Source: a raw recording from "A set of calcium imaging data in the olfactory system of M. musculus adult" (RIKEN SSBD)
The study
In vivo two-photon GCaMP imaging of the adult mouse olfactory system, from sensory neurons to mitral/tufted cells, comparing activity during nasal airflow and during odors at several dilutions.

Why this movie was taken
It is one trial of a concentration series that also includes blank trials and a benzaldehyde mixture. The living mouse is tracheotomized and artificially sniffed, one cycle per 0.6 s (inferred). GCaMP3 reports calcium in olfactory bulb mitral/tufted cells, inferred to be dendrites in glomeruli; no structure is labelled. Odor: mixture containing valeraldehyde, 1:100 (read from the file label; proportions unknown). Stimulus times are not recorded; onset near 55 s is inferred from sampled trials of the series, and offset is unknown. Both panels show the same 509 x 24 µm strip (0.66 µm per pixel, enlarged 3x). Top: fluorescence, gray, gamma 0.8. Bottom: dF/F against the mean of 48-53 s, 4 µm blur: black no change, red +30%, yellow +80%, white +150% or more, blue -25%, cyan -50%. 207 frames, 0.106 s apart, each the mean of 3 scans, cover 48.0-69.8 s of a 73 s recording. There is no motion or bleaching correction and the detector offset is not subtracted, so tissue movement can also change dF/F.

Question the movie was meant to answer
Does fluorescence along the strip change around the odor period or with the sniff cycle, and if so where, when and in which direction?

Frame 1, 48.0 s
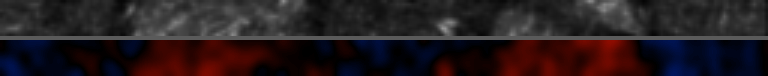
The strip crosses the input layer of a living mouse's olfactory bulb, where sensory axons carrying the same odorant receptor converge on a glomerulus and release glutamate onto mitral and tufted cell dendrites. Depolarized dendrites admit calcium, which GCaMP3 reports as brighter fluorescence, while periglomerular and other local interneurons restrain both the sensory terminals and the dendrites. Because the mouse is tracheotomized, a pump probably sets nasal airflow at about one sniff per 0.6 s. Other work describes sensory neurons that are intrinsically mechanosensitive and entrain the bulb to nasal airflow (PMC5906445), so glomeruli may pulse before any odor arrives. The valeraldehyde-containing mixture, expected near 55 s, will test which glomeruli are excited, suppressed or unaffected on top of that rhythm.

At this moment the bulb is in its pre-odor state, but not uniformly quiet. Two textured dendritic territories, each roughly 100 µm across and so plausibly one glomerulus or a close pair, sit about 7-9% above their own baseline average, with patches near 15%, while the tissue at both ends lies slightly below its own and the gap between them is at its mean. The selective rise suggests dendrites caught in an airflow-driven or spontaneous calcium transient. One frame cannot separate these from tissue movement; repetition at the sniff interval without any shift of landmarks would favour airflow drive.

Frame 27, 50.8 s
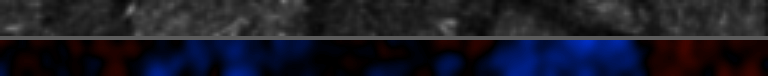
The two dendritic territories are cycling before the odor is due, and the one farther along the strip, next to the dark gap, swings most. It falls from about 9% above its mean at 48.0 s to about 11% below at 49.0 s, peaks again near 49.8 and 50.4 s, and is about 10% below now. The other cycles in step with roughly half that swing. Peaks and troughs recur every 0.6 s, as expected if each sniff depolarizes the dendrites through airflow-sensitive sensory input. The baseline averages over this rhythm, so the present dip is probably a trough between pulses, not odor-evoked inhibition.

Tissue at both ends also swings, by only 3-4% and out of step with the two territories, so different glomeruli are probably driven at different moments of the sniff. Pump-driven movement is an unlikely main cause, because landmarks stay within a fraction of a micrometre through the cycle. The fall of about 20% in 0.3 s is also within GCaMP3's reach, since its transients can decay in about 0.2 s, at least in heart cells (PMC4630588).

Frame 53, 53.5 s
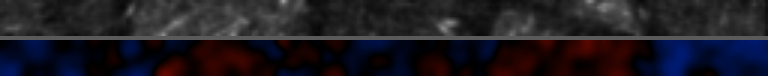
The mitral/tufted dendrites are still in their pre-odor rhythm. The far territory peaks about 6-8% above its mean at 51.6, 52.1, 52.8 and 53.4 s, sinks about 10% below it at 51.9, 52.5 and 53.1 s, and has just passed its latest peak. Folded on a 0.6 s cycle, each sniff gives a rise and a slightly slower fall with no plateau. That shape fits brief airflow-driven glutamate input followed by calcium clearance. The peaks are not growing, so there is no sign yet of odor drive.

The near territory follows in step, peaking only 3-7% above its mean but missing no sniff, so glomerular input probably differs in strength. Tissue beyond the far territory is nearly opposed to it, and is about 7% below its mean now. The offset is regular from sniff to sniff, and landmarks move far less than a micrometre, so differently timed airflow input explains it better than a shared tissue shift.

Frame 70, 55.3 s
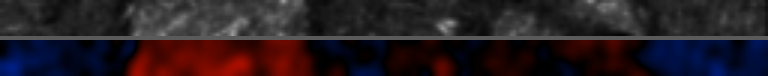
The dendrites of the near territory probably start their odor response now. GCaMP3 rises from about 2% below its mean at 55.0 s to about 13% above it at 55.3 s, almost uniformly across about 110 µm and stopping sharply at the territory's edges. The climb begins as an ordinary airflow peak of 6-7% at 55.1-55.2 s, but continues when earlier sniffs had already turned down: at this phase the territory was within a few percent of its mean at 53.5, 54.1 and 54.7 s. It is now about twice the height of earlier peaks. Sensory axons tuned to a mixture component probably released glutamate together here, and the shared rise suggests one glomerulus or a similarly driven pair.

The far territory does not join in: it dips at 54.3 and 54.9 s, peaks at 54.6 and 55.2 s, and is already falling again, its usual airflow cycle. This selectivity, with landmarks in place, argues against movement as the main cause. One pulse is not proof, however; persistence or growth over following sniffs would support odor drive.

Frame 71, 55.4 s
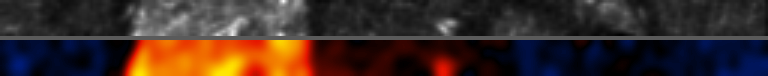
The near territory's dendrites are now being strongly driven. In about 0.1 s GCaMP3 rises from roughly 13% to 50% above its mean, exceeding 70% in patches, well beyond any earlier pulse shown here, and the territory's edges stay put. This makes an odor response to the mixture much more likely than the routine cycle. Synchronous sensory glutamate release probably depolarizes many dendrites together, opening NMDA receptors and voltage-gated calcium channels. The rise is strongest in patches, as expected if the dendrites differ in drive or indicator brightness.

The far territory slips from slightly above its mean to slightly below it, consistent with its usual fall toward the trough at this sniff phase. Lateral inhibition could add to that fall, but one ordinary dip cannot show it. The opposite direction of the two territories argues further against a shared tissue shift. A small bright structure in the gap is also raised, to about 30% at its brightest, and surrounding gap tissue is about 5% above baseline, perhaps from weak activity or scattered light.

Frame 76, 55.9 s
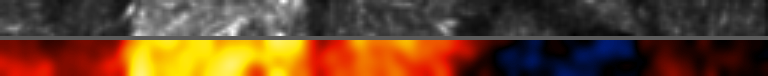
A second group of dendrites has joined the odor response. Dendrites in the gap beside the near territory climb from just above their mean at 55.4 s to about 25% at 55.7 s and 30-60% now, ending near the small bright structure. Since they keep rising while the near territory dips, scattered light from it cannot be the main cause. The gap therefore probably holds a dim glomerulus, recruited about 0.3 s later by less sensitive or slower-activated sensory axons, or by delayed release from inhibition.

The near territory peaks at about 80-85% at 55.5-55.6 s, sags to roughly 60% at 55.8 s, then rebounds to about 80%, one sniff after its 55.3 s rise. Renewed sensory input is apparently adding calcium before the last pulse clears. Tissue at the near end also begins to rise, to about 20%.

The far territory has meanwhile pulsed early. It reached about 12% above its mean at 55.6 s, some 0.2 s before its next airflow peak was due, and has now slipped slightly below its mean. The same early pulse reached 34% in a trial of this series at 1:300, so the first odor sniff probably excites this glomerulus briefly or shifts the timing of its input.

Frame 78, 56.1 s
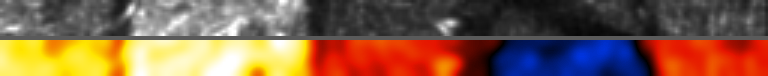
The second odor-driven sniff is splitting the bulb's input layer into glomeruli that rise and glomeruli that fall. The near territory's dendrites climb from about 80% to 125% above their mean, so new sensory glutamate is adding calcium to what the first pulse left. Dendrites at the near end jump from about 20% to 85%, and those beyond the far territory rise from near their mean to about 35%. Both ends start about one sniff after the near territory, so they probably contain dim glomeruli with less sensitive or later-firing inputs.

The gap dendrites meanwhile ease from about 45% to 30%, so they are not simply following their brighter neighbour.

The far territory has fallen steadily since its early pulse and is now about 14% below its mean. An airflow trough is due at this phase and earlier troughs reached about 10%, so inhibition is not yet shown. GABA from periglomerular or short-axon cells, or reduced receptor drive, could be adding to the fall. Landmarks have moved less than a micrometre, which argues against displacement. Persistence through the next expected peak is the test.

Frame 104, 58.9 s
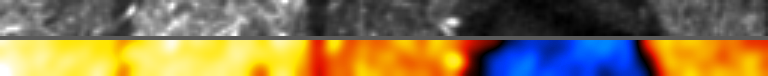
The odor response has become a stable, sniff-modulated pattern. At comparable peaks, near-territory dendrites rise from about 125% above their mean at 56.1 s to about 140% at 57.9 and 58.5 s, the near end from 85% to 140%, and the tissue beyond the far territory from 35% to about 90-100%. The present drop of the near territory to about 105% and of the tissue beyond to about 60% matches 57.0-57.1 s, so it is within-sniff clearance rather than odor offset. The near pulses now crest about 0.2 s earlier in the sniff than they did before the odor, so odor has changed their timing as well as their size.

Gap dendrites crest about 0.1 s before the near territory in each sniff, at 57.1-57.2, 57.8 and 58.4 s, and are climbing now while it is at its trough. Their input is therefore phase-advanced rather than slow.

The far territory settled about 25% below its mean by 57 s and has stayed there, its rhythm almost abolished. The fall slowed as calcium clearance would, over about 0.35 s, and was complete before landmarks had shifted a micrometre, so movement is an unlikely cause. The strands that dimmed are those that had pulsed with airflow. Lateral inhibition, including suppression of sensory terminals, and loss of receptor drive both remain possible.

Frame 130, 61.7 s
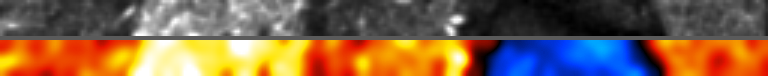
The odor response is changing balance as the end groups of dendrites lose drive while the gap gains. Near-end peaks fall from about 137% above their mean at 59.1 s to 119% at 60.3 s, 97% at 60.9 s and 63% at 61.4 s. The tissue beyond the far territory holds peaks of about 93-100% until 60.9 s, then manages only about 57%. The near territory still pulses to about 120-125%, and gap peaks grow from about 60% at 58.4 s to 85% at 60.8 s and 76% at 61.4 s, so bleaching or a general loss of signal cannot explain the change. Adaptation of some sensory axons is plausible, and the odor may be thinning in the nose. Threshold alone is a poor explanation, because in a trial of this series at 1:8100 the tissue beyond responds while the gap hardly does.

The strip has also been slipping, and the small bright structure now lies about 4 µm from its starting place, so movement may contribute to these gradual changes.

The far territory remains about 25% below its mean without visible recovery. Its suppression therefore does not track the end groups, although the near territory could still sustain lateral inhibition.

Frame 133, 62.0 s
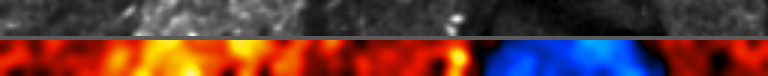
All the excited dendrites are now losing calcium together, as expected if the sensory axons have paused glutamate release and the dendrites are pumping and buffering calcium away. In 0.3 s the near territory falls steadily from about 110% to 55% above its mean, the gap from about 50% to 25%, the near end from about 45% to 20%, and the tissue beyond the far territory from about 50% to 15%. The far territory barely changes, so a general loss of fluorescence is not the cause.

Part of this is the usual within-sniff fall, but by the earlier rhythm the near territory should be starting to rise by now, and it is already well below its 58.9 s trough of about 105%. Odor drive is therefore probably ending, though a late or weak sniff is possible; a missing next pulse would support offset. The gap, which had been strengthening, now falls with the rest.

The far territory stays about 25% below its mean, so its suppression has not yet eased as excitation drops. Slow GABA-B inhibition or still-reduced sensory drive could explain that lag.

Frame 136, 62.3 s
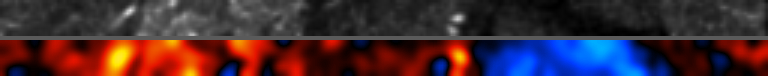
The excited glomeruli have missed their next odor pulse, so the 62.0 s test favours odor offset. By the earlier rhythm, near-territory dendrites should have peaked around 62.1 s, one sniff after their 120% peak at 61.5 s. Instead they fall without a rebound, from about 55% to 24% above their mean, and the fall slows as it proceeds. That is the expected shape when sensory glutamate stops and pumps and buffers clear the remaining calcium, filtered by GCaMP3's own decay. The gap and both end groups sink to roughly 5-15%. A single failed sniff is possible, but trials of this series at 1:300 and 1:8100 collapse within a few tenths of a second of the same time, as a set odor valve would produce.

One slender process at the near territory's edge brightens instead, from about 50% to 65% on average and to about 90% at its brightest. It was already visible before the odor. It may belong to a cell with later or longer-lasting activity, but the strip is now displaced by up to 5 µm, its largest slip so far, so movement through focus could also do this.

The far territory remains about 25% below its mean, so its suppression is outlasting most of the excitation. Slow inhibition or still-reduced sensory drive remains possible.

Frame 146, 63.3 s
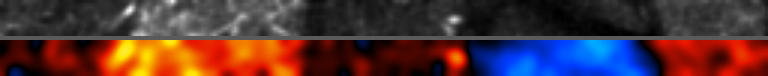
The near territory's sensory input has resumed, so its dendrites are pulsing again after one missed sniff. They bottom out at about 16% above their mean at 62.4 s, climb to about 62% by 62.8 s, fall to about 29% at 63.1 s and are back at about 46% now. The sniff interval is kept, but the peaks are far below the earlier 140%. The swing still exceeds the weak pre-odor rhythm, and the pulses crest earlier in the sniff than the pre-odor ones did, closer to the odor phase. Residual odor therefore plausibly adds to airflow drive after the main stimulus has ended; in other work, small transients after an odor were likewise attributed to incomplete clearance (PMC6597857).

The gap and near-end dendrites do not rejoin, consistent with input too weak to recruit them. Tissue beyond the far territory rises from about 9% to 22% just now. The strip is sliding back toward its starting place, though still a few micrometres off, so movement may contribute to that rise.

The far territory stays about 25% below its mean, without visible rhythm or recovery.

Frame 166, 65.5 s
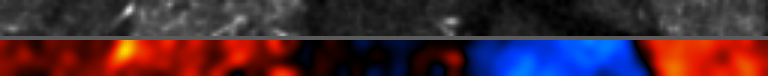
The near territory's excitation is fading while tissue at the ends regains some. Near-territory peaks fall from about 53% above their mean at 64.0 s to 50% at 64.6 s, 40% at 65.1 s and 38% at 65.2 s, and troughs from about 26% to 19% now, so each sniff probably delivers less glutamate. The gap fades to its mean, so its input has apparently stopped.

Both end groups go the other way. Tissue beyond the far territory climbs from about 20% at 63.7 s to 35-45% from 64.5 s onward, and is about 33% now. The near end goes from under 10% to about 13%, after a surge to about 22% at 65.1 s. Thinning odor alone would not produce this regrowth. Delayed or rebound activity is possible, but the strip has been sliding back by a few micrometres over these seconds, so movement may contribute.

The far territory stays about 25% below its mean although the near territory has weakened, so ongoing inhibition from that neighbour alone is an unlikely explanation. The strip now lies within about 1-2 µm of its starting place and the far territory has not recovered, so displacement is an unlikely explanation too. Lasting inhibition or lost sensory drive gains weight.

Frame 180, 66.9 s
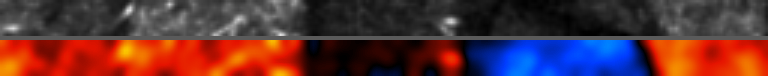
The near territory's dendrites have settled into a small, steady sniff rhythm, so the fading I described at 65.5 s has stopped. GCaMP3 peaks at about 35-40% above its mean at 65.8, 66.4 and 66.9 s, falling to about 15-20% between peaks, probably as each sniff's glutamate pulse is followed by calcium clearance. This may be returning airflow drive, residual odor, or both, on a baseline not yet recovered.

Near-end dendrites now crest with them, from about 13% to 23% at 65.8 s and nearly 30% now. That suggests their 65.1 s surge was also sniff-locked, although shared movement could synchronize both. Tissue beyond the far territory holds around 35-45% with little rhythm, and most of the gap stays near its mean.

The far territory remains about 25% below its mean and almost flat. Because its neighbours still pulse, a general loss of airflow cannot explain this. Its strands keep their outlines but are dim, and the strip is within about a micrometre of its starting place, so its own drive is more likely suppressed or lost than out of focus.

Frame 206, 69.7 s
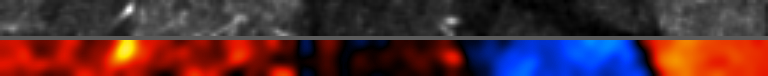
The bulb holds a steady sniff rhythm that has not returned to its pre-odor state. Near-territory dendrites reach roughly 35-45% above their mean at 66.9, 68.2, 68.8 and 69.4 s and drop to 15-20% at 67.4, 67.9 and now. Folded on 0.6 s, the highs and lows fall into separate phases, so glutamate input probably still arrives with each sniff, without further decay. The near end follows and has strengthened, its peaks rising from about 30% to 38%; the gap follows faintly. Shared airflow drive fits, although small tissue motion could add.

The slender process at the territory's edge crests about 0.15 s after its neighbours, so it may belong to a differently timed cell or move slightly through focus with each sniff.

The far territory stays about 25% below its mean and tissue beyond at about 40-45% above, both nearly flat, more than seven seconds after the main excitation collapsed. A trial of this series at 1:300 keeps the same opposite offsets with landmarks held within about a micrometre, so prolonged suppression beside sustained excitation is more plausible than a lasting tissue shift. Which cells sustain either state is not shown here.

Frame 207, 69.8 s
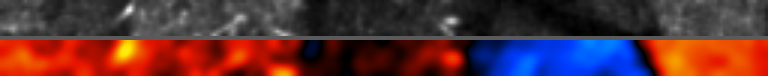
The near territory's dendrites are probably starting another sniff pulse. GCaMP3 rises in one frame from about 19% to 25% above its mean across most of the territory, at the phase where earlier cycles left their trough. Renewed glutamate release from sensory axons fits. The near end rises too, from about 22% to 31%, and the gap only faintly, while landmarks barely move. One small step is weak evidence alone, but its timing matches the rhythm.

The slender process eases slightly as the dendrites around it brighten, which again suggests different timing or a shift through focus.

The far territory stays about 25% below its mean and the tissue beyond it about 45% above, so neither visibly shares this pulse. Their offsets probably reflect a lasting change in drive or inhibition rather than displacement, since the strip lies close to where it started. The recording runs on to 73 s, so later recovery is untested here.

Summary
In olfactory bulb glomeruli, sensory axons excite mitral/tufted dendrites while local interneurons restrain both; GCaMP3 reports the resulting calcium. From 48 to 55 s the dendrites cycled every 0.6 s, by about ±9% in the far territory and ±4% in the near one, with landmarks moving only about 0.1 µm per sniff, so airflow-driven input is the likely cause. At 55.3-55.4 s the near territory rose abruptly to about 50% above its mean, then pulsed to about 140%, cresting 0.2 s earlier in the sniff than before. The gap joined by 55.7 s and both ends by 56.0-56.1 s. The far territory gave one small early pulse at 55.6 s, then fell to 25% below its mean by 57 s and lost its rhythm. Gap peaks grew to 85% by 60.8 s while the near end weakened. Excitation collapsed at 61.6-62.4 s, probably at odor offset. Smaller near-territory pulses resumed at 62.8 s and continued to 69.8 s; the near end and the tissue beyond the far territory also stayed raised. The strip slipped by up to 5 µm around 58-63 s and largely returned, so gradual changes then are less certain.

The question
Largely answered. Around the inferred odor period fluorescence rises in the near territory (55.3 s), then the gap (55.7 s) and both ends (55.9-58 s), and falls in the far territory (55.7-57 s). Other trials of the series support an odor cause. In the blank the means stay within about 5% of baseline apart from a 7-8% rise in the gap, which may reflect airflow or residual odor. At 1:300 the pattern repeats with landmarks within about a micrometre. At 1:8100 the near territory still rises to over 100% above baseline, the near end and gap hardly respond, and the far territory falls only about 14%, keeps a rhythm and partly recovers. Sniff-timed modulation is visible before odor in every region, strongest in the far territory; during odor everywhere except the far territory; and afterwards mainly in the near territory. The far decrease is therefore odor-dependent and not mainly movement. Its percentage probably understates the loss, because detector offset is included. Stimulus and sniff signals were not recorded, and the mechanism is not shown.

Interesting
1. The far territory loses its airflow rhythm and stays low for over seven seconds after its neighbours' excitation collapses. It dims in the same strands that had pulsed, and it is the territory excited by the benzaldehyde mixture at 1:8100, when the near territory dips by about 14%. Lateral inhibition or odor suppression of its own sensory neurons could explain this; antagonism between odorants at sensory neurons is widespread in other work (PMC7335155). Confidence is high for odor-dependent suppression, low for the mechanism. Imaging sensory axons in the same glomerulus, then blocking GABA-A and GABA-B receptors, would separate them.

2. Gap dendrites start about 0.3 s after the near territory but then crest about 0.1 s before it in every sniff, here and at 1:300. A less sensitive glomerulus with phase-advanced input fits. Confidence is high for the timing, low for the mechanism. Recorded airflow, sensory-axon imaging and single mixture components would test it.

3. The near territory misses a pulse near 62.1 s, then resumes smaller pulses. These are strongest at 1:100, weaker at 1:300 and nearly absent at 1:8100, and they sit closer to the odor phase than the pre-odor phase, which favours residual odor added to airflow drive. Confidence is moderate. Photoionization odor recordings and pump timing would settle it.

